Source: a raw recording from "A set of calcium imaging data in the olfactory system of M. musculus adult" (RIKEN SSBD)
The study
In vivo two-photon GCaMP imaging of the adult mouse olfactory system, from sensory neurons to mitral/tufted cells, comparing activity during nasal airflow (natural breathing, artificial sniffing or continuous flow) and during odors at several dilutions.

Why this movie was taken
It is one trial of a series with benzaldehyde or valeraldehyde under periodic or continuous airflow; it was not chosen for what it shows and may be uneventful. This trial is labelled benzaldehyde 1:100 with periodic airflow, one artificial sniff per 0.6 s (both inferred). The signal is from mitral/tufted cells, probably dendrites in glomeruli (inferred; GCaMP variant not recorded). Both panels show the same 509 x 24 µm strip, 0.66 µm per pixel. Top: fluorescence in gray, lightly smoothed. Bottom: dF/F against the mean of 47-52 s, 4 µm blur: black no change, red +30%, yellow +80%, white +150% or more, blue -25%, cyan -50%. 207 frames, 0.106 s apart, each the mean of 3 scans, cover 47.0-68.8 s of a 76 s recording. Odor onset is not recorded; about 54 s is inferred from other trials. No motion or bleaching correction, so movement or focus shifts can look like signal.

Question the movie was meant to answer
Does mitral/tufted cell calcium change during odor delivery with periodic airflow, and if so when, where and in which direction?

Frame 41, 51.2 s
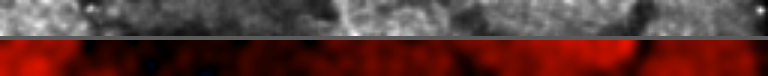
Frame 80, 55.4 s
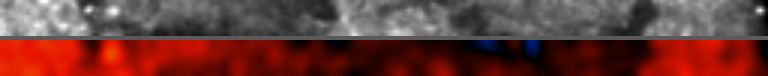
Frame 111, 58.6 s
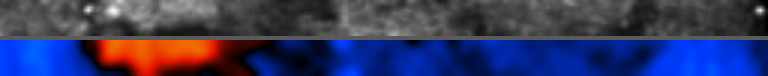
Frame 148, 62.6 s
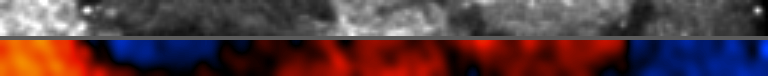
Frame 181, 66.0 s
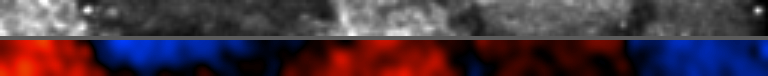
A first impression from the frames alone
Two sniffs of excitation switch to several seconds of suppression. Seen: the glomerulus rises once around 54.9-55.0 s and more strongly, to about +24%, at 55.3-55.4 s, then is below its mean by 55.7 s. The kymograph shows no crest above the mean again until about 63.5 s. Excitation followed by suppression is known in mitral and tufted cells, but a sign change within about one sniff across a whole glomerulus separates several candidate mechanisms. Inference: receptor input arriving before inhibition builds, fast receptor adaptation, or delayed antagonism. My earlier notes say the sequence repeats in the second benzaldehyde trial.

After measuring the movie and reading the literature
Brief odor excitation, then seconds of suppression
In both benzaldehyde trials with artificial sniffs, calcium in one cluster of mouse smell-relay dendrites rose for about two sniffs, then dropped below its usual level and stayed low for several seconds, recovering later than its neighbours; why is untested.

Three tests this finding needs could not be run: a blank trial with the same valve switching, a measure of axial focus, and imaging of sensory axons. Cause is therefore untested.

Before odor every glomerulus brightens and dims about every 0.60 s, matching the inferred artificial sniffs. In the glomerulus at the right-hand end ordinary crests average +0.20 and reach +0.28. The two odor-onset crests are +0.32 and +0.41; later ones stay below the mean until 63.3 s. Sniff by sniff the means are +0.07, +0.05, -0.30, -0.34, -0.41. The reader's sequence is there, but the first crest is only marginally unusual in this trial. The second periodic benzaldehyde trial is clearer, with crests of +0.59 and +0.80 followed by suppression. That makes two of two.

Under the same periodic airflow, valeraldehyde also excites then suppresses this glomerulus in two of two trials, but more slowly and to about -0.13 rather than -0.30 to -0.40. So speed and depth, not the biphasic shape, differ between odors. Lateral shifts are at most 0.2 µm during the event in the benzaldehyde trials, and correction changes little. Subtracting the adjacent dark gap enlarges the effect. Scan averaging and display cannot create it.

The continuous-airflow benzaldehyde movie looks similar, but its structure shifts steadily from 55 s, by about 1.5 x 0.9 µm, and new spots enter view. It is not counted as a clean repeat.

The neighbours limit the claim. Five of six regions in one trial, and four of six in the other, rise and then fall below baseline; one stays excited. A neighbour falls almost as fast. What distinguishes the end glomerulus, in two of two trials, is the deepest late suppression and recovery at 63.9-65.0 s, against 60.4-60.6 s for the others, when odor seems to end. These recovery times depend on threshold and detector offset.

Inhibition within the bulb would fit suppression across most of the strip. Yet this glomerulus stays low after the excited neighbour's response ends, so reduced sensory input or slow inhibition remain open. The nearest paper opened reports biphasic glutamate input in 26 of 748 glomerulus-odor pairs, and finds suppressed calcium very rarely paired with excitatory glutamate. The two-sniff flip does not by itself separate these mechanisms.

The likely source, Iwata et al. 2017, could not be read; file names suggest these trials underlie its Figure 8 / S8. I rate this a modest new case of a known kind: one glomerulus, two clean trials.

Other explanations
1. Reduced sensory input (receptor adaptation, transmitter depletion, or the odor inhibiting its receptor).
For: F's suppression outlasts apparent odor offset by 3-4 s in 2 of 2 trials; in published dual imaging, suppressed calcium very rarely coincides with excitatory glutamate signals.
Against: adaptation alone must also reduce the airflow-driven baseline. Input not imaged. About 40%, overlapping with inhibition.

2. Airflow or valve change.
For: in 136, D, E and F dip to about -0.3 at 54.5-54.9 s just before the rise; no blank exists.
Against: 140 dips less (F -0.18, D -0.08 at its lowest), and periodic valeraldehyde has the same flow regime with slower, weaker suppression. Sole cause about 7%; contributor to the first crest about 25%.

3. Focus shift or brain movement.
For: small shifts are time-locked to odor onset and offset in all six movies and large in both continuous ones.
Against: in 138/139 they are at most 1 px in the event, shift correction changes little, and B rises while F falls. About 5% for 138/139; a serious contributor in 136.

4. Neuropil light.
For: the gap beside F itself goes +0.10 then -0.24.
Against: subtraction enlarges the effect. About 2%.

5. Projection, averaging or display. Three-scan averaging (0.1 s) and fixed-contrast display can blunt crests but not create a seconds-long sign change; my sniff averaging blurs timing by about 0.3 s, but single-frame crests show the same. Percentages do depend on baseline and detector offset: late F in 138 is -0.40, or -0.48 with a dark level removed, and the threshold recovery time moves from 63.9 to 67.4 s. About 1%.

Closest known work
Nearest opened: PMC8059884. Glutamate and mitral/tufted calcium in glomeruli under artificial inhalation. Same: dynamics over several sniffs, including biphasic excitatory-and-suppressive glutamate responses in 3.5% (26/748) of glomerulus-odor pairs, and odor-dependent time courses. Differs: biphasic count is for input; no switch after a fixed number of sniffs in the passages read. Left as new: one glomerulus where benzaldehyde flips the response within about two sniffs and suppression outlasts odor.

PMC11908152 (opened, passages): awake mitral/tufted glomeruli, benzaldehyde included; suppression and excitation grow with concentration. Differs: concentration, not sniff-by-sniff sign.

PMC7378796 (opened, passages): sniff-locked GCaMP signals. PMC3610170 (opened, passages): glomerular odor dynamics; not this sequence in passages read. PMC7335155 (opened, passages): mixture antagonism in receptor neurons.

Not opened (abstract openings only): PMC6597857, PMC4585128, PMC6397952, PMC4672005. Patterson 2013, Diaz-Quesada 2018 and Eiting & Wachowiak 2020 are cited in PMC8059884 for sequences of excitation and suppression or related dynamics; not opened.

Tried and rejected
- Continuous trial 136 as a clean third repeat: rejected after registration showed progressive structural drift.
- F as the only biphasic or clearly fastest glomerulus: rejected.
- C as suppressed in both trials: only in 138 (139: -0.05, 2.4 SD).
- A biphasic shape specific to benzaldehyde: rejected; valeraldehyde 142 and 143 also pass in F.
- First excited sniff as plainly unusual in 138: not so (+0.32 against maximum +0.28); clear in 139 (+0.59).
- Neuropil spread and lateral drift as causes in 138/139: rejected.
- Bright spot as brightness standard: unusable.

